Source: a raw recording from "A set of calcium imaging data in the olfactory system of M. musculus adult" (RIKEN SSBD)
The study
In vivo two-photon GCaMP imaging of the adult mouse olfactory system, from sensory neurons to mitral/tufted (M/T) cells, comparing activity during nasal airflow and during odors at several dilutions.

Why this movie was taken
It is one trial of an odor series, here amyl acetate, 1:100 (dilution inferred from the file name), in a living, tracheotomized mouse. GCaMP3 reports calcium in M/T cells of the olfactory bulb, probably their dendrites in glomeruli (inferred). Artificial sniffing, one cycle per 0.6 s, is also inferred. Both panels show the same 509 x 509 µm field, 1.99 µm per pixel. Left: fluorescence in gray, fixed contrast. Right: dF/F against the mean of 48-53 s, blurred; black no change, red +30%, yellow +80%, white +150% or more, blue -25%, cyan -50%. 88 frames, 0.429 s apart, 3-frame running mean, cover 39.9 to 77.3 s of an 81 s recording. Stimulus times are not recorded; onset near 55 s is inferred from other trials, and the offset is unknown. The scan is too slow to resolve sniffs, so flicker or banding may be aliasing. No motion or bleaching correction.

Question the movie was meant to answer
Does M/T cell calcium change around the odor presentation, and if so where, when and in which direction?

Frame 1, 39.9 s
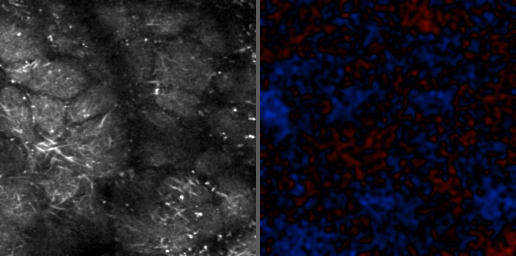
The olfactory bulb is at rest here, probably in its glomerular layer, where each odor channel enters the brain. GCaMP3 outlines rounded neuropil domains, mostly about 60-130 µm across, compatible with mouse glomeruli, whose median effective diameter is about 78 µm (PMC12686850). Several hold bright branching fibers, probably apical dendrites and tufts of M/T cells. The dark seams between them are probably unlabelled periglomerular cells and glia, and the broad dark band may be the shadow of a surface vessel.

In mice generally, sensory neurons expressing the same receptor converge on the same few glomeruli and release glutamate onto M/T dendrites, while local interneurons restrain both partners. Sensory neurons can also respond to airflow itself, so M/T cells may be active before any odor arrives. Amyl acetate should therefore engage only some glomeruli, and could raise calcium in some and lower it in others through inhibition.

Roughly 15 s before the inferred onset, no glomerulus stands out. Calcium differs from the later reference period only weakly, in patches of both signs: about +2% over the glomerulus with the thick dendrites and at most about -8% over some neighbours. Brief airflow-driven activity is possible, but the first frame averages fewer raw frames and is noisier, so these patches cannot be called events.

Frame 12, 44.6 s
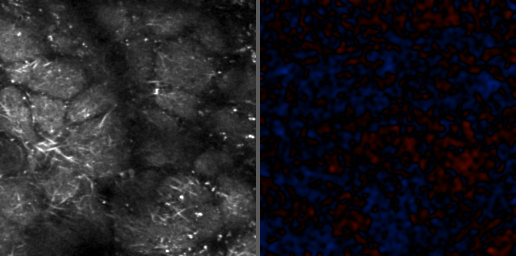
The M/T network is still at baseline, with weak, short-lived calcium fluctuations and no sustained response. The faint increase over the glomerulus with the thick dendrites did not persist into the next frame, which fits noise or a very brief event.

One glomerulus at the edge of the field, beside the cluster of oval ones, is more convincing. Its calcium starts about 8% below reference, is about 4% above it at 42.5 s, dips at 43.3 s, is slightly above again at 43.8 s and near or below reference by 44.6 s. Because these changes roughly fill one glomerulus while its fibers hold their position, they are probably shared input to the dendrites of its sister M/T cells, from spontaneous or airflow-driven sensory firing or shifting local inhibition. The dip and return within about 1.3 s also suit aliased sniff-locked activity.

The rise of about 5% now over a dim glomerulus across the dark band is too weak to call. These fluctuations set the level that an odor response must exceed.

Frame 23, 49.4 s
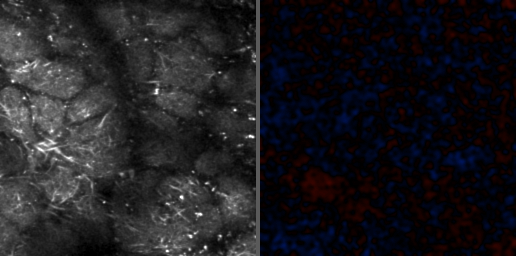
The M/T network is still at baseline, but individual glomeruli fluctuate separately. In the small glomerulus bordering the thick dendrites, calcium falls below reference by 45.5 s, stays low to 46.8 s, is near reference at 47.6 s and is modestly above it at 49.4 s. The edge glomerulus flagged earlier dips at 46.3 s, rises at 48.5 s and is back near reference now. One neighbouring oval glomerulus brightens only around 46.8 s.

Because the changes roughly fill single glomeruli, differ in timing and leave the fibers in place, tissue movement is an unlikely sole cause. Sister M/T dendrites probably share fluctuating sensory drive, perhaps from airflow, shaped by local inhibition. Aliasing of a 0.6 s sniff should repeat about every 1.5 s, so it fits the slower swing beside the thick dendrites poorly.

The dim glomerulus across the dark band has moved from slightly above to slightly below reference, a similarly weak fluctuation. Since the reference window has begun, these small deviations describe background variability, not odor responses.

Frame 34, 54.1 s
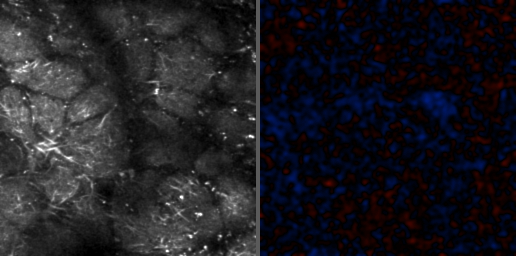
The M/T network is still at baseline, with no sustained response before the inferred odor onset. Across the oval glomeruli and the large one beside them, calcium alternates weakly: low at 49.4, 51.1, 52.4 and 54.1 s, higher at 50.2, faintly at 51.9, and at 53.2 s. That spacing is close to the 1.5 s expected if a 0.6 s sniff is aliased, so these dendrites may share airflow-locked sensory drive, with the apparent rhythm too slow. Common tissue pulsation could also contribute.

The small glomerulus bordering the thick dendrites behaves differently: its rise at 49.4 s reverses by 50.2 s, stays low to 51.1 s, and dips partially again at 53.2 s, probably reflecting its own input and local inhibition.

Now calcium falls in an oval glomerulus across the dark band. The fall roughly fills it, suggesting reduced drive or inhibition of its sister dendrites, but a weaker dip there at 51.1 s means it is not yet an odor response.

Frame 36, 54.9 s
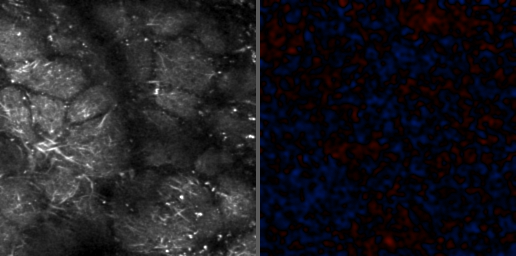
The M/T network shows no clear odor response yet, although the inferred onset is only moments away. The dip in the oval glomerulus across the dark band has largely gone by 54.5 s, so its sister dendrites probably lost excitatory drive, or were inhibited, only briefly.

The candidate to follow is a glomerulus further along that side, at the edge of the field. Its calcium rises faintly at 54.5 s and more clearly by 54.9 s, over a patch about the size of the glomerulus, while its fibers hold position. This could be the start of odor-driven sensory input or another spontaneous or airflow-driven fluctuation. Because the running mean blends neighbouring frames, two successive rises are not yet independent evidence.

In the large glomerulus with the thick dendrites, calcium rises weakly in a strip, while the small glomerulus below and its surroundings dip. The strip crosses only part of the glomerulus, so aliased sniff-locked activity fits better than shared odor input.

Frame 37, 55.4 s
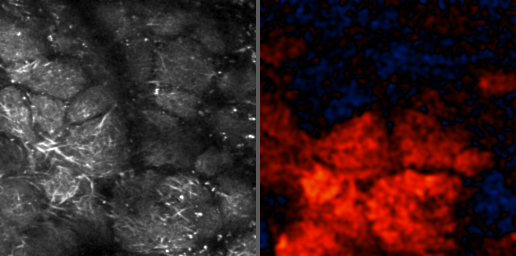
The M/T network now shows its first strong response, probably to amyl acetate: within one frame, calcium rises by roughly 15-35% across many neighbouring glomeruli. The glomerulus with the thick dendrites, the small one bordering it (the strongest, at about +33%) and the large one across from it all respond, as do dimmer neighbours. The rise fills glomeruli and stops at the unlabelled seams while fibers stay in place, so movement is unlikely. Sensory axons are probably releasing glutamate onto sister M/T dendrites, opening NMDA receptors and calcium channels.

The ovals and other glomeruli on one side of the field are still silent, but the response ends there along a line parallel to the scan lines. The scan had probably passed them before the odor took effect, so their silence is not selectivity. One glomerulus at the far edge rises by about 10% beyond that line and may have responded first. An area near the far edge dips by about 5%; it lies among the responding lines, so brief interneuron inhibition is possible there. The running mean dilutes the response and blurs its timing. The edge glomerulus flagged at 54.9 s has faded, so it was probably a fluctuation.

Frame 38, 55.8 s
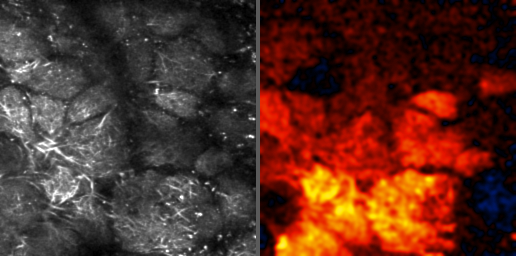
The odor response, probably to amyl acetate, is strengthening and recruiting more glomeruli, but their M/T dendrites follow different time courses. Calcium roughly doubles, to about +65% in the small glomerulus bordering the thick dendrites and +45-55% in the large one across from it. The running mean would also turn an abrupt step into such a ramp. The glomerulus with the thick dendrites barely changes, so its newest raw calcium may already be back near baseline, perhaps through weaker drive, inhibition or an unfavourable sniff phase.

An oval glomerulus across the dark band now joins at about +35%, brightening with sharp edges, as do ovals at the near edge. The scan probably passed them before onset.

The oval touching the thick-dendrite glomerulus now also rises, to about +11%. The large oval in that cluster stays near reference, and the area near the far edge stays about 5% low; there, interneuron inhibition is possible but unproven. The faint, field-wide rise ignores seams, suggesting out-of-focus neuropil.

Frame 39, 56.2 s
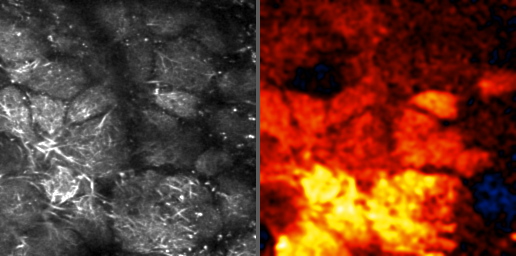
The odor response is still growing, and it now separates M/T dendrites into strong, moderate and spared groups. Calcium reaches roughly +90% in the small glomerulus bordering the thick dendrites and in the neuropil below it, with the large one across at about +60-75%. Strands leaving the small glomerulus brighten too, so calcium probably rises along M/T dendrites, perhaps through spiking. Three roughly equal steps could still be one abrupt rise spread by the running mean.

Two ovals beside the thick-dendrite glomerulus about double, to roughly +25-35%, with clear seams between them. This later recruitment could reflect weaker or delayed receptor input, the order of the scan or a different sniff phase. The thick-dendrite glomerulus barely changes, suggesting a brief or already fading drive, while the oval across the dark band still climbs, from about +35% to +45-50%.

The large neighbouring oval stays near reference and the patch near the far edge about 5% low, so both are at least not excited; inhibition remains unproven.

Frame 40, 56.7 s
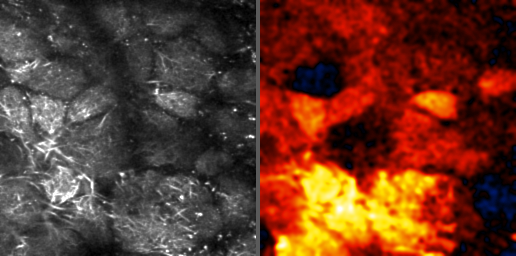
The odor response is splitting into sustained and transient forms. M/T dendrites have levelled off near +95% in the small glomerulus bordering the thick dendrites, and near +70% in the core of the large one across. Three rising steps and then a plateau fit an abrupt onset, smeared by the running mean, with sensory drive continuing.

The thick-dendrite glomerulus instead drops from about +25% to below +10% while its neighbours stay high. Three similar values and a sharp fall are what a single bright raw frame would leave, which strengthens the earlier idea of a brief burst. Feedforward inhibition from periglomerular cells may have cut it off, or its input may have been short; GCaMP3 would hide part of this speed.

The middle of the three ovals rises further, to about +45%, while its neighbour at the edge weakens from about +35% to +25%. A dim glomerulus at the near edge, beside the small one, is joining slowly, at about +30%. The large oval stays near reference, dark against its brightening surroundings up to its border with the active middle oval. Lateral inhibition could hold it there, but out-of-focus light may also mask a small dip.

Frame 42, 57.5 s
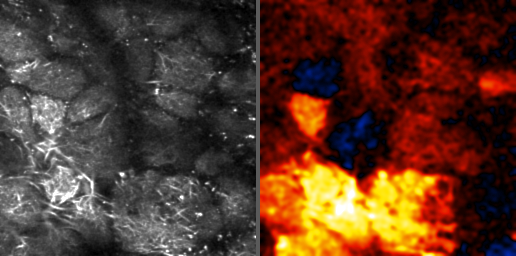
The odor map is sharpening: calcium stays high in the strongly driven M/T dendrites while weaker neighbours drop out or dip below baseline. The small glomerulus bordering the thick dendrites holds near +100%, the large one across near +60-80% and the middle oval near +50%, suggesting continued sensory drive. The dim near-edge glomerulus beside the small one keeps climbing, to about +45%.

The oval across the dark band falls from about +50% to +13%, and the one beside the middle oval from about +27% to +5%, so both responses were transient. Each stayed high for three frames before falling, which suits one bright raw frame, a burst lasting no longer than about a sniff. Adaptation of their input, local inhibition or an aliased sniff phase could explain this; the fading field-wide haze contributes too.

Parts of the large oval and of the thick-dendrite glomerulus dip to roughly -7 to -10%, although the average across the thick-dendrite glomerulus is only back at reference. Burst followed by cut-off makes periglomerular inhibition of M/T dendrites plausible, although loss of airflow-driven excitation remains possible. Fibers hold position, so movement is unlikely. The far-edge patch has returned to reference, so any inhibition there was brief. A small corner glomerulus is newly about 7% low.

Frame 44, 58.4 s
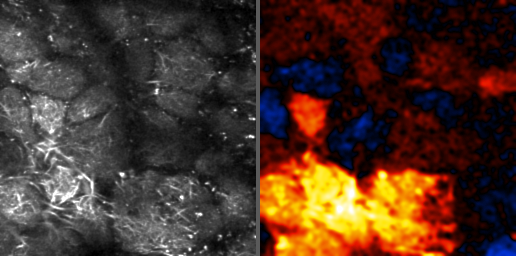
The odor map is contracting around a few strongly driven glomeruli, while others pass from response into mild suppression. The small glomerulus bordering the thick dendrites holds near +93% and the core of the large one across near +70%. The near-edge glomerulus beside the small one still climbs, to about +60%, so sensory drive probably continues.

The oval at the near edge, earlier above +30%, slips below reference at 58.0 s and reaches about -8%. The oval across the dark band also crosses from +13% to slightly below. Both resemble the thick-dendrite glomerulus, parts of which stay near -8% without deepening: excitation followed by cut-off, as periglomerular inhibition of M/T dendrites could produce.

The small corner glomerulus is the most suppressed, at about -13% and deepening after almost no excitation; lateral inhibition or lost airflow drive could explain it. A dim glomerulus beside the dark band also dips, to about -7% at its center. The middle oval eases to about +40%. The out-of-focus haze is fading too, probably unmasking some dips and deepening them, so their size is uncertain.

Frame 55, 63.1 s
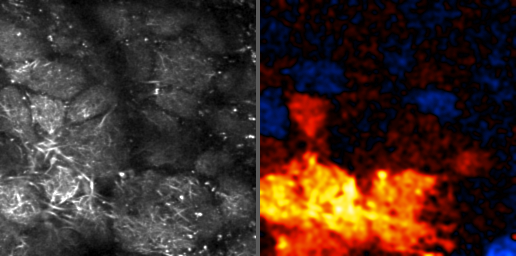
The odor map has settled into a sustained state, with drive to most excited glomeruli slowly weakening. About 8 s after onset, the small glomerulus bordering the thick dendrites is still near +75% and the core of the large one near +60%, so odor input probably continues. Both have eased, and the middle oval slips from about +40% to +25%. The near-edge glomerulus behaves differently: it peaks at about +74% near 59.7 s and stays near +70%. Receptor adaptation or presynaptic inhibition acting on some inputs could explain the difference; in mice, habituation after a 30 s odor appeared to arise in the sensory neurons (PMC4585128).

Suppression is weak but persistent. The corner glomerulus settles near -16%, the deepest dip in the field. The oval across the dark band reaches about -8 to -10% by 59.2 s and stays there, as lasting inhibition or lost airflow drive could produce; the large and edge ovals also remain slightly low. The partial dip in the thick-dendrite glomerulus is gone by 62.3 s. The fading haze would deepen it, so this recovery is probably real.

A dim glomerulus beyond the large responder climbs gradually from 61.4 s to about +15%, perhaps through weak, slowly accumulating input or release from inhibition.

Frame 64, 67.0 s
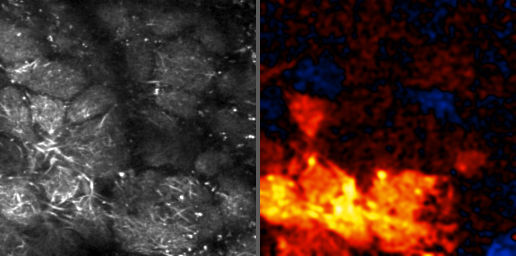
The odor map is largely holding about 12 s after onset, so sensory drive probably continues, although the strongest response is still easing. In the small glomerulus bordering the thick dendrites, M/T calcium slips from roughly +75% to +55%, while the bright neuropil beside it stays near +85-90% and the near-edge glomerulus near +63%. The middle oval holds near +25%. Unequal decay fits receptor adaptation or presynaptic inhibition acting on particular inputs better than bleaching alone.

Suppression is lifting unevenly. The edge oval recovers most of its dip by 67.0 s, while the oval across the dark band recovers only slightly and the corner glomerulus goes from about -16% to -11%. Inhibition could be waning, or airflow drive returning.

The dim glomerulus beyond the large responder does not keep climbing: it is weaker at 64.0 s, stronger, at about +20%, at 64.4-64.8 s, weak at 65.7 s and up again at 66.1-66.6 s. Such swings fit aliased sniff-locked input to its dendrites better than slow accumulation.

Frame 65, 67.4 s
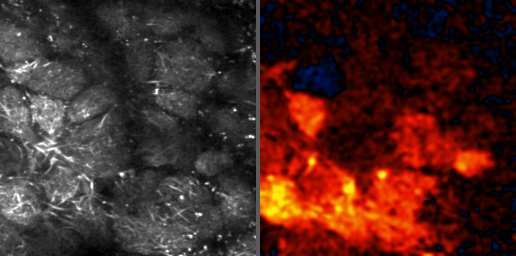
The odor map abruptly reorganises about 12 s after onset, probably because odor delivery has just ended. M/T calcium falls within one frame in the sustained responders: roughly +55% to +30% in the small glomerulus bordering the thick dendrites and in the core of the large one across, and +85% to +55% in the bright neuropil beside them. GCaMP3 decay and the running mean would make even a sudden loss of sensory drive look partial. The near-edge glomerulus alone does not fall, staying near +63%.

Other glomeruli rise at the same moment. A dim one across the dark band, excited briefly at onset, reaches about +22%; the dim one beyond the large responder climbs from about +17% to +42%; the middle oval goes from +25% to +39%. The ovals at the near edge and across the band, and the corner glomerulus, all lose their dips. Opposite changes that follow glomerular borders argue against bleaching or a focus shift. Release from interneuron inhibition, with rebound or returning airflow drive, could explain these rises. The map switches at this same time in two further trials of the odor, so a chance odd sniff is unlikely.

The center of the large oval is still slightly low, so its suppression has not fully lifted.

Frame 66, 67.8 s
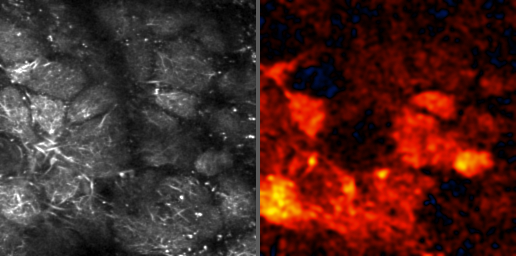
The switch that began at 67.4 s is spreading: sustained responders keep losing drive while glomeruli that were suppressed now become excited. The oval across the dark band, near +8% one frame ago, brightens to about +30% throughout, with a sharp seam around it. Its M/T dendrites have therefore gone from excited to suppressed and back to excited. This overshoots reference, so returning airflow drive alone is a weaker explanation. Rebound after periglomerular inhibition, or a sensory off-response, fits better; in mice, about 2% of odor-responding glomerular regions showed OFF responses (PMC3578271). The one-frame lag may only reflect scan timing, as at onset.

The dim glomerulus beyond the large responder climbs further, to about +52%, and the one across the dark band to about +27%. A cluster of bright fibers beside the large oval, hardly active during the odor, rises to about +33%. Meanwhile the large responder and the small glomerulus bordering the thick dendrites ease to about +15-25%. A second step in the same directions is what the running mean would make of one abrupt change, so it adds little by itself.

The large oval as a whole is back at reference, though its center stays dim, so its suppression is largely lifting.

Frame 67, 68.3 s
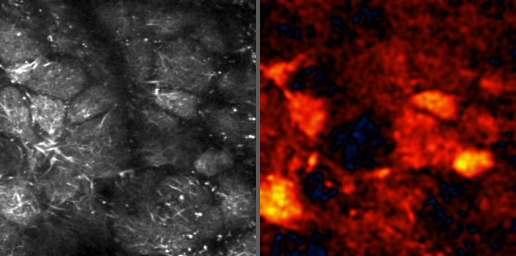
The odor-driven state is collapsing, and strongly driven M/T dendrites are now back near baseline. In the small glomerulus bordering the thick dendrites, calcium drops from roughly +20% to about reference, slightly negative in parts, while the large responder across falls to about +10-15%. This third downward step since 67.4 s is what the running mean would make of an abrupt loss of drive, which strengthens odor offset.

The thick-dendrite glomerulus also slips from about +4% to reference, with parts a few percent below. Lingering periglomerular inhibition after sensory drive stops, fading haze or an unfavourable sniff phase could each contribute.

The off-excited group does not follow. The oval across the dark band rises further, to about +41%, and the dim glomerulus beyond the large responder reaches +60%, whereas the one across the band no longer climbs. A glomerulus at the far edge, which responded at onset, joins late at about +16%, and the fibers beside the large oval reach about +40%. The near-edge glomerulus stays near +55%, so drive is not lost everywhere. The dip in the large oval has gone from most of its area.

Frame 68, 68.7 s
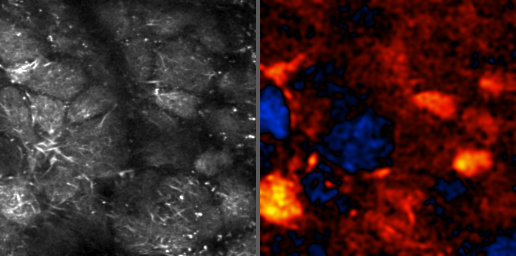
The off-response is proving brief in some glomeruli, and suppression now takes over more of the M/T network. The dim glomerulus across the dark band falls from about +24% to +7%, and the middle oval from about +33% to +9%. Both stayed raised for about three frames before dropping, as one bright raw frame in the running mean would leave. Their rise was therefore probably a short burst.

The edge oval swings furthest, from about +12% to -14% across its whole outline. The thick-dendrite glomerulus falls to about -5% on average, and near -10% in parts, as its dip fills in. The corner glomerulus, briefly released from suppression, is again about 8% low. With fibers in place and borders respected, periglomerular inhibition or lost airflow drive to sister dendrites is likelier than movement.

The oval across the band weakens only partly, to about +33%, while the dim glomerulus beyond the large responder and the near-edge one stay near +50-55%, so their drive or calcium clearance outlasts the others'. The far-edge glomerulus still climbs, to about +21%.

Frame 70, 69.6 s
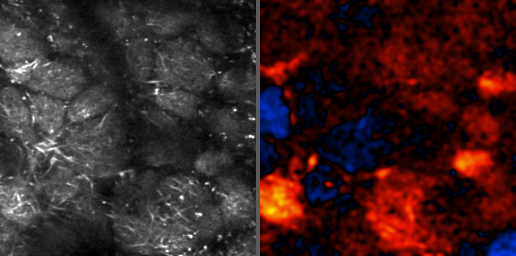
The M/T network is not simply shutting down: the large responder across from the thick dendrites regains some excitation while several off-responses fade. Its calcium climbs from roughly +10% to +18%, and to about +24% in its core, along its fibers, which hold position. Loss of odor drive since 67.4 s may therefore not be the whole story. Residual odor, sniff-locked airflow input or release from inhibition could re-excite its dendrites. The running mean could also turn one bright raw frame into this ramp, so whether the rise lasts is unknown.

The far-edge glomerulus reaches its own late peak of about +26%, two seconds after the switch, so excitation at the presumed offset is staggered between glomeruli. The oval across the dark band drops from about +33% to +13%, ending most of its off-excitation, and the dim one across the band returns to reference.

Suppression eases in the thick-dendrite glomerulus but stays near -13% in the edge oval, and the corner glomerulus is back at about -15%, so any inhibition is recovering locally rather than across the network. The near-edge glomerulus and the dim one beyond the large responder remain strongly raised, though slightly weaker, near +40-50%, consistent with continuing input or slow calcium clearance.

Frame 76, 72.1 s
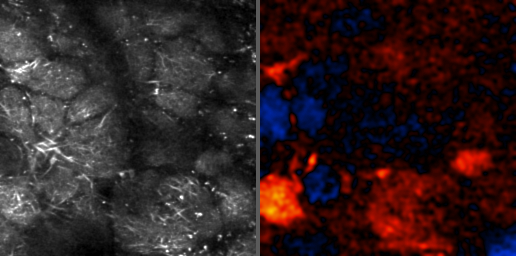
The M/T network is winding down unevenly: remaining excitation fades over seconds while suppression shifts between glomeruli. The large responder's re-excitation does not grow after 69.6 s; it eases slowly to roughly +13%, so it was probably a small rebound rather than renewed drive. The dim glomerulus beyond it slips from about +41% to +26%, and the far-edge glomerulus falls from about +26% almost to reference. These declines outlast typical GCaMP3 decay, suggesting lingering odor or slowly waning sensory input.

The middle oval, excited through most of the odor response, falls below reference from about 70.0 s and reaches roughly -8% across its outline. The small glomerulus bordering the thick dendrites also becomes more uniformly, though mildly, suppressed, near -5%, and the corner glomerulus stays about 11% low. Meanwhile the thick-dendrite glomerulus recovers to reference by 71.3 s, against the fading haze. Opposite changes in neighbours argue against bleaching alone and fit local periglomerular inhibition or differing airflow drive. The near-edge glomerulus remains strongly excited, slightly weaker at about +42%.

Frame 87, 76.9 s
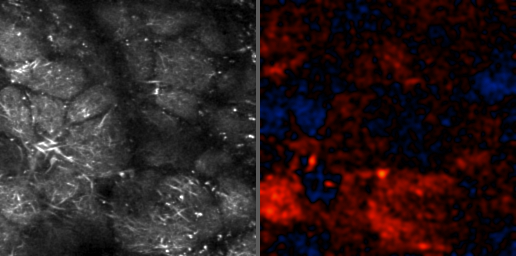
The M/T network is returning toward rest, but neither excitation nor suppression has fully cleared about 22 s after onset. The near-edge glomerulus, the strongest holdout, declines steadily from roughly +42% to +23%, and the dim one beyond the large responder falls from about +26% to +9%. Declines this slow exceed GCaMP3 decay, so lingering odorant or waning sensory firing is likely. The large responder no longer fades: it stays near +11%, suggesting a residual drive or a raised baseline.

Suppression is clearing glomerulus by glomerulus. The corner one, about 13% low until 72.6 s, is back near reference by 75.2 s. The edge oval lifts to about -4%, after shallowing at 72.6-73.0 s and deepening again by 75.2 s, and the small glomerulus bordering the thick dendrites is nearly at reference. The middle oval stays about 6% low, perhaps through lasting local inhibition or reduced airflow drive. The far-edge glomerulus, excited after the switch, slides from about 73 s to roughly -8%, perhaps its own delayed undershoot.

The small bright spots along thick fibers stay raised by about 30-40%. They brightened with the odor or at the switch and the tissue shifted sideways by well under a micrometer, so lingering dendritic calcium is likelier than drift, though slight focus change is possible.

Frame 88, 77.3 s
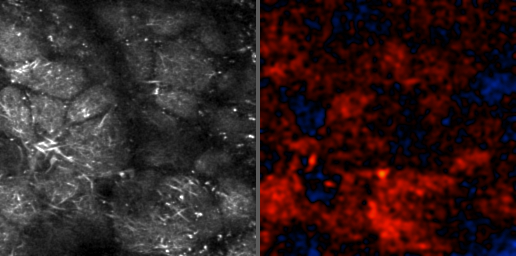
The M/T network is still relaxing toward rest at the end of the movie, with sniff-scale fluctuation probably riding on leftover odor effects. In the edge oval, calcium goes from about -4% to +5% within one frame, the middle oval's dip shrinks slightly, and the oval on its other side rises from about +4% to +12%. These neighbours move in the same direction, as they did before odor, so shared airflow drive or pulsation is likelier than inhibition lifting separately in each glomerulus. The last frame also averages fewer raw frames, which exaggerates such steps.

The slower after-effects persist: the near-edge glomerulus stays excited but weaker, near +18%, the large responder remains near +13%, and parts of the small glomerulus bordering the thick dendrites stay slightly low.

Over the trial, calcium rose abruptly in selected glomeruli near 55 s, fell or reversed in others, and reorganised near 67 s. Odor offset remains the likeliest cause of that switch. Both changes recur at the same times in two further trials, so they follow the stimulus schedule rather than chance, but without recorded valve times or a blank trial the odor itself is not proven as their cause.

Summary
In the olfactory bulb, sensory neurons sharing a receptor converge on particular glomeruli and excite M/T dendrites there, while local interneurons restrain them. From 39.9 to 54.9 s, GCaMP3 showed only weak fluctuations, mostly within 5-8% of reference. Several repeated about every 1.5 s, as aliased 0.6 s sniffs should, so some were probably airflow-driven. At about 55.4 s, calcium rose across many neighbouring glomeruli, probably because amyl acetate had arrived. By 57.5 s, the small glomerulus bordering the thick dendrites had levelled off near +100% and the core of the large one across near +70-80%, while a near-edge glomerulus climbed slowly to about +74%. The thick-dendrite glomerulus gave only a brief burst, with parts below reference by 57.5 s. By 58.4 s, several ovals were mildly suppressed and a corner glomerulus was about 13% low. This map largely held, slowly weakening, until 67.0 s. From 67.4 to 68.3 s it reorganised: main responders lost most of their calcium, while the oval across the dark band and the dim glomerulus beyond the large responder became excited. Odor offset is the likeliest cause. Most signals then relaxed over seconds, but weak excitation and suppression remained at 77.3 s.

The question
The movie answers partly. M/T calcium clearly changes near the inferred odor onset: 54.9 s shows only weak patches of both signs, whereas 55.4 s shows a broad, glomerulus-bounded rise. The direction differs by place. At 58.4 s, the small glomerulus and its large neighbour are strongly excited, while the corner glomerulus and several ovals lie below reference. At 68.3 s, a different set is excited, and 77.3 s shows incomplete recovery. The rises far exceed baseline fluctuations; most dips, at about -5 to -16%, are closer to them. Two other trials of the same odor show the onset and the 67.4 s switch at the same times, in largely the same glomeruli, so both are locked to the stimulus schedule. Without recorded stimulus times or a blank trial, the movies cannot prove that odor rather than valve or airflow changes caused them, and the running mean and line scan blur exact latencies.

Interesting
First, the oval across the dark band was excited, then suppressed to about -10%, then excited again to about +40% at 68.3 s, and did the same in the other two trials. This could be rebound from inhibition or a sensory off-response. I am confident of the sequence, less of its cause. Varying odor duration while imaging sensory terminals and M/T dendrites separately would test it.

Second, the thick-dendrite glomerulus gave a burst of about one sniff and then fell silent while neighbours stayed active. Feedforward periglomerular inhibition could cut off its drive. I am confident of the burst, but the dip after it averaged only a few percent. Locally blocking GABA receptors, with faster imaging and a blank-air control, would test it.

Third, after 67.4 s the small glomerulus fell slightly below reference, while the near-edge one, which had also been slowest to rise, stayed near +55% and declined to about +18% over 9 s. Input may outlast odor in some channels. I am fairly sure of the difference. Repeated trials with measured odor concentration and sensory-terminal imaging could separate lingering odorant from prolonged firing.

